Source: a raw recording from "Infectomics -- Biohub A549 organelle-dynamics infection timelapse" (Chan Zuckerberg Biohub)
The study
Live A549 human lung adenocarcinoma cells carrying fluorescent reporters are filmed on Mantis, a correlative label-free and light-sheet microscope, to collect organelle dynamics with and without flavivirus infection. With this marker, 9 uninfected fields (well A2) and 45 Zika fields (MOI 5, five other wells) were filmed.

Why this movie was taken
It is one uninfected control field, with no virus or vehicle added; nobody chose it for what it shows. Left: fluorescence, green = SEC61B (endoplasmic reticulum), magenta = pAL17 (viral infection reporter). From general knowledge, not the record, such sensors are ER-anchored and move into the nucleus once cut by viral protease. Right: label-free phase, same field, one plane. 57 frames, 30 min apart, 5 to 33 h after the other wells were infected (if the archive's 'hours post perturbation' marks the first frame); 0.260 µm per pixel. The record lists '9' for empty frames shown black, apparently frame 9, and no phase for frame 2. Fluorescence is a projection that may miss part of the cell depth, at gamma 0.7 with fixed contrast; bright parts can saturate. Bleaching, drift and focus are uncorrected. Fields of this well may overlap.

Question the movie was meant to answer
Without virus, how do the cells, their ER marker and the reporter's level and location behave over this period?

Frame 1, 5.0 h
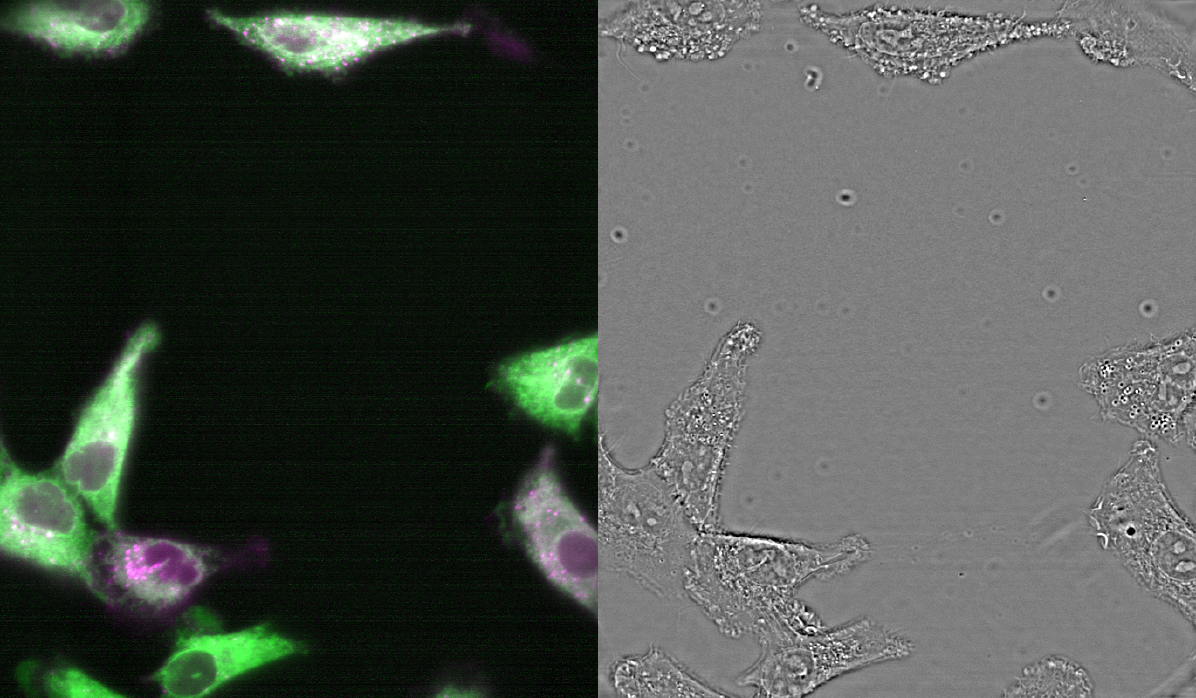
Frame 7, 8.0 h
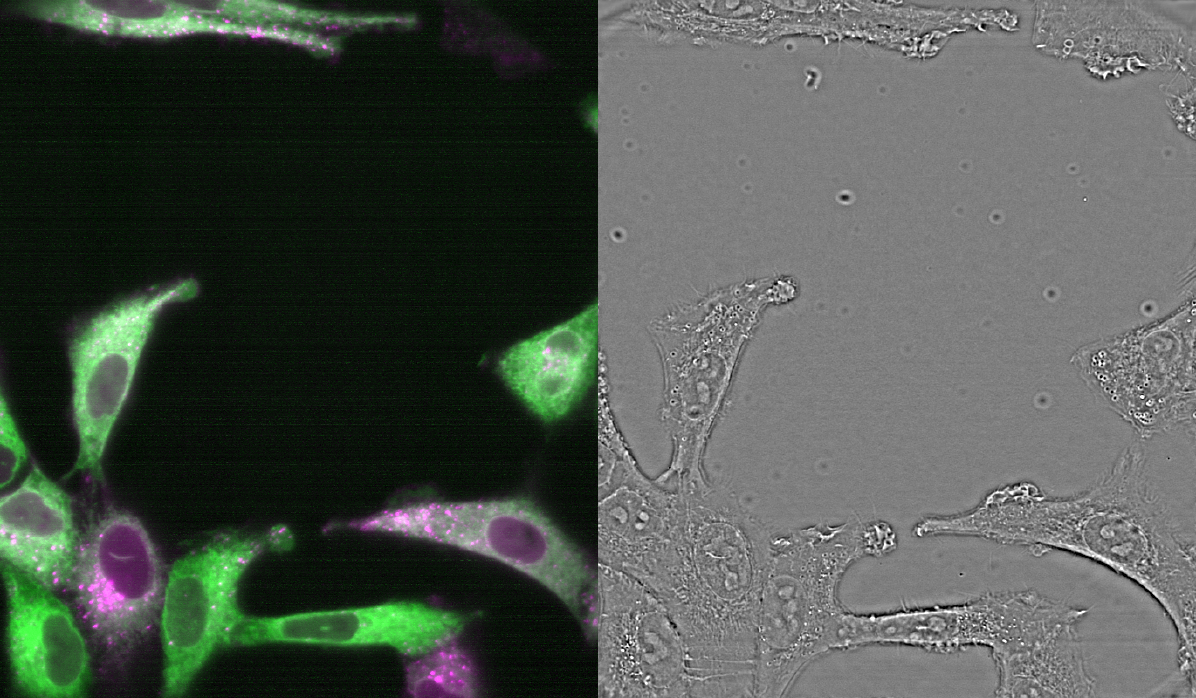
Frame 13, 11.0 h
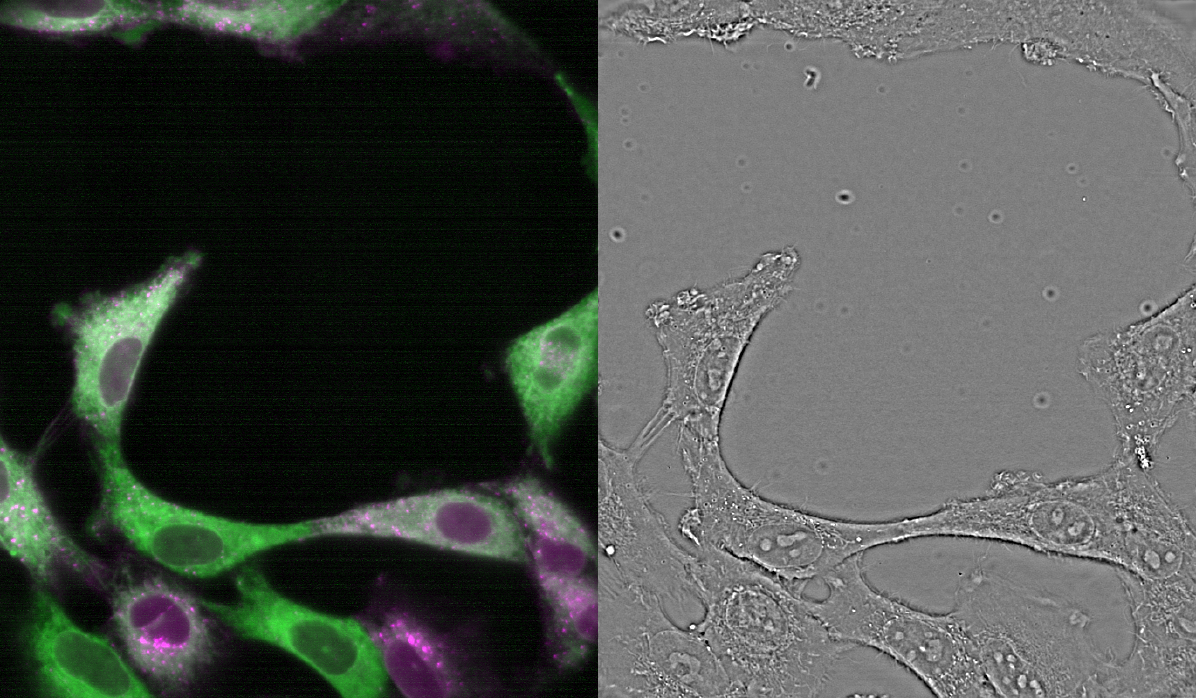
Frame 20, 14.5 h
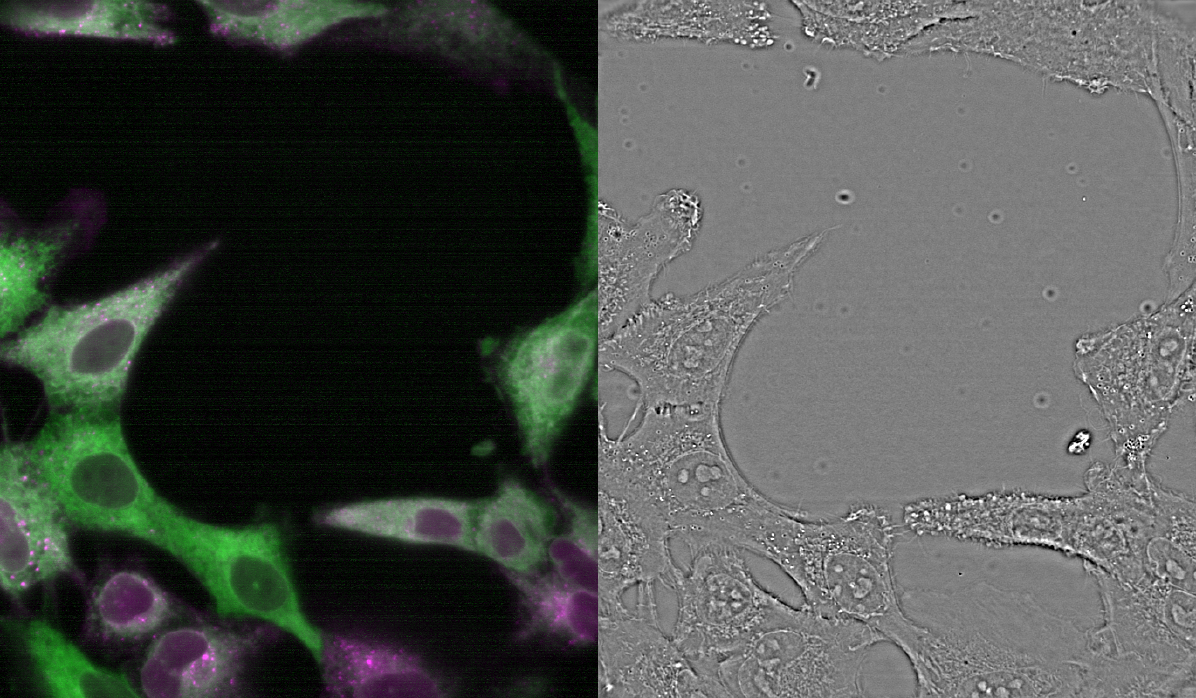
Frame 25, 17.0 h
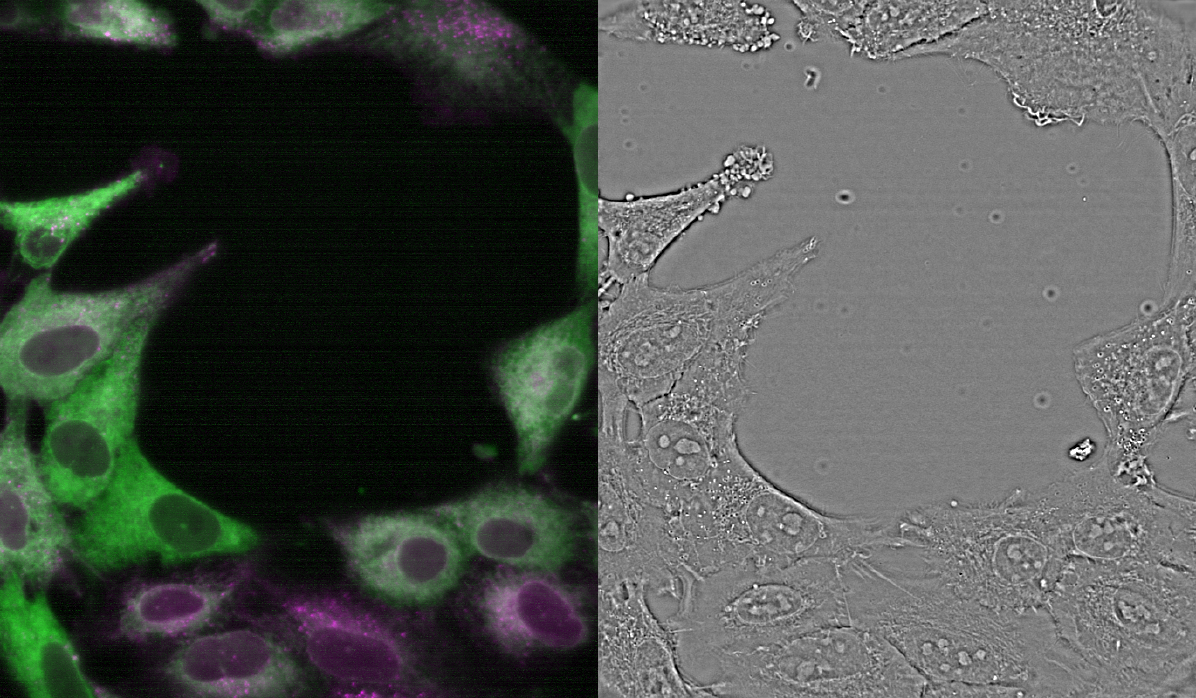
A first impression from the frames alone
A compact SEC61B focus sits inside one interphase nucleus for at least 11 h, probably 18 h, until mitosis. Seen: a bright SEC61B spot lies well inside the nuclear outline from 12 to 23 h. It appears as a short rod or curve at about 20.5 to 21.5 h, while the cell slides, turns and becomes a margin cell. A similar spot in the bottom SEC61B-rich cell at 5 to 8 h is probably the same cell. The mother rounds at 23.5 h, and no equally prominent focus is obvious in the daughters at 25 to 33 h. The notes do not mention it. Known from other work: nuclear envelope and ER invaginations can reach deep into nuclei and often touch nucleoli, and SEC61B can mark the inner nuclear membrane. Inference: this is a long-lived nucleoplasmic-reticulum tube seen end-on, or an intranuclear membrane body, stable through migration and cleared by envelope breakdown. An ER fold above or below the nucleus could look the same in projection.

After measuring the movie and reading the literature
A membrane spot in one nucleus lasts 18 hours
In one uninfected lung cancer cell, a small spot of endoplasmic-reticulum marker appears within the nuclear outline, beside a nucleolus, in all 36 usable frames over 18 hours until the cell divides; it is probably a known kind of nuclear-envelope infolding, though its depth was not tested.

Two tests that the interpretation needs could not be run: the archive projection has no z-planes to place the spot at depth, and there is no lamin or pore marker. What follows is one cell, in one control field.

The spot is real. A SEC61B-rich nucleus can be followed frame by frame from 5.0 to 23.0 h, with the spot in 36 of 36 usable frames. It is 1.59 to 2.75 times the local nuclear level, at least 3.3 SD above its surroundings, unsaturated, about 2 by 1.5 µm, and rod-like near the end. The search was hand-seeded, and in 3 of 36 frames another point in the mask scored higher.

It travels with the nucleus. With the spot masked, phase images registered in 29 of 33 frame pairs, and in those the spot moved a median of 0.26 µm relative to nucleolar landmarks. That covers 8.5 to 23 h. Four pairs before 9 h failed, with apparent shifts of 0.6 to 3.2 µm, so early co-movement is seen but not measured. A phase-dense body coincides with the spot (at or above the 92nd percentile in 30 of 35 frames), less well in five frames after 18 h. This argues against a free cytoplasmic fold. It does not exclude a dimple in the top or bottom of the envelope, which projection could make look internal.

The spot is lost around division. By eye, similar structures are also absent after division in two other cells, one here and one in fov3. One of two daughters gains a smaller focus: indented envelope at 24.5 h, blob near the rim at 25.0 h, isolated focus from 25.5 h, detected in 14 frames and on a phase-bright dot in all 14. Its lack of evident magenta, and the 30 min gaps, leave its origin open.

Foci were flagged in 4 of 5 other movies, three of them from the same well, but the detector is insensitive and some hits are weak, so no prevalence or Zika comparison is claimed.

A nuclear-envelope tube beside a nucleolus is the best explanation, at about 70%. Such tubes, their nucleolar contacts, their stability in interphase and a post-mitotic origin are all described in the nearest paper opened, the review PMC9243388. The record does not mention them. At most, the phase counterpart and one post-mitotic sequence are new. This illustrates a known structure rather than a discovery.

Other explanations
1. Dimple or ER fold at the top or bottom of the nucleus: about 15%. A dimple fixed to the envelope would also move with the nucleoli, so registration rules out only a free cytoplasmic fold. The phase-dense body in the nucleolar plane counts against it but is one plane. Needs z.
2. Closed membrane body or inner-membrane-only infolding, perhaps from high SEC61B: about 12%. For: SEC61B-rich cell, no neck, no evident magenta in the daughter. Against: a weakly SEC61B-positive neighbour has a longer line, and the daughter's focus follows a rim indentation.
3. Aggregate, debris, hot pixel or other: about 3%. Against: 36 of 36 frames, travels with the nucleus, unsaturated.
4. Different cells spliced together: not supported by frame-by-frame tracking.
For the daughter, inheritance of the mother's body, or a false join between the blob at frame 41 and the focus at 42, is not excluded at 30 min spacing.

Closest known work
Nearest opened: PMC9243388 (review, passages read). It reports that Fricker 1997 described nuclear-envelope channels with ER proteins, partly associated with nucleoli; that Broers 1999 found them highly stable in interphase by long-term GFP-lamin imaging; that tubular ones seem mainly vertical in cells on coverslips; and Fricker's proposal that they come from infoldings unresolved at envelope reassembly. Same: position, persistence, nucleolar contact, suggested origin. Differs: SEC61B in A549, a label-free counterpart. The two primary papers were not opened (the identifier tried for Fricker was unavailable), so their durations were not compared.
PMC5547041 (passages read): channels can form in interphase; drug-induced ones fall to control level within 24 h of removal. Differs: induced.
PMC6929123 (passages read): hormone-induced channels, lost without mitosis. Differs: induced, labile.
PMC13327547 (passages read): progerin-induced inner-membrane foci in interphase, lobulation after division. Differs: progerin.
PMC11455740 (assembly review): not available.
Left as new: at most the phase counterpart and one post-mitotic sequence, neither found in the passages read.

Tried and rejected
Wrong-cell tracking, saturation and a cytoplasmic fold moving independently of the nucleus (from 8.5 h) were rejected. Not used as evidence: magenta co-enrichment (bleed-through), and detector counts as prevalence or Zika comparison. The four failed registration pairs are reported, not counted as support; they probably reflect a narrow, fast-moving cell, but that is inference. Registration was pairwise; cumulative drift was not tested. Segmented area jumps in some frames (2, 3, 18) by leakage into cytoplasm, so distances to the outline there are approximate. Phase percentiles favour any point by a nucleolus; no control for other nucleolar-edge points was run.
ARTEFACT CHECK: the projection could place a surface dimple over the nucleus, and this is the main unresolved risk. Size reduction, 8-bit display and gamma affect size and contrast but cannot easily make one spot follow a nucleus for 36 frames. No averaging over time was used for detection; the mean radial profiles are summaries only. A check samples fov3 every second or third frame.

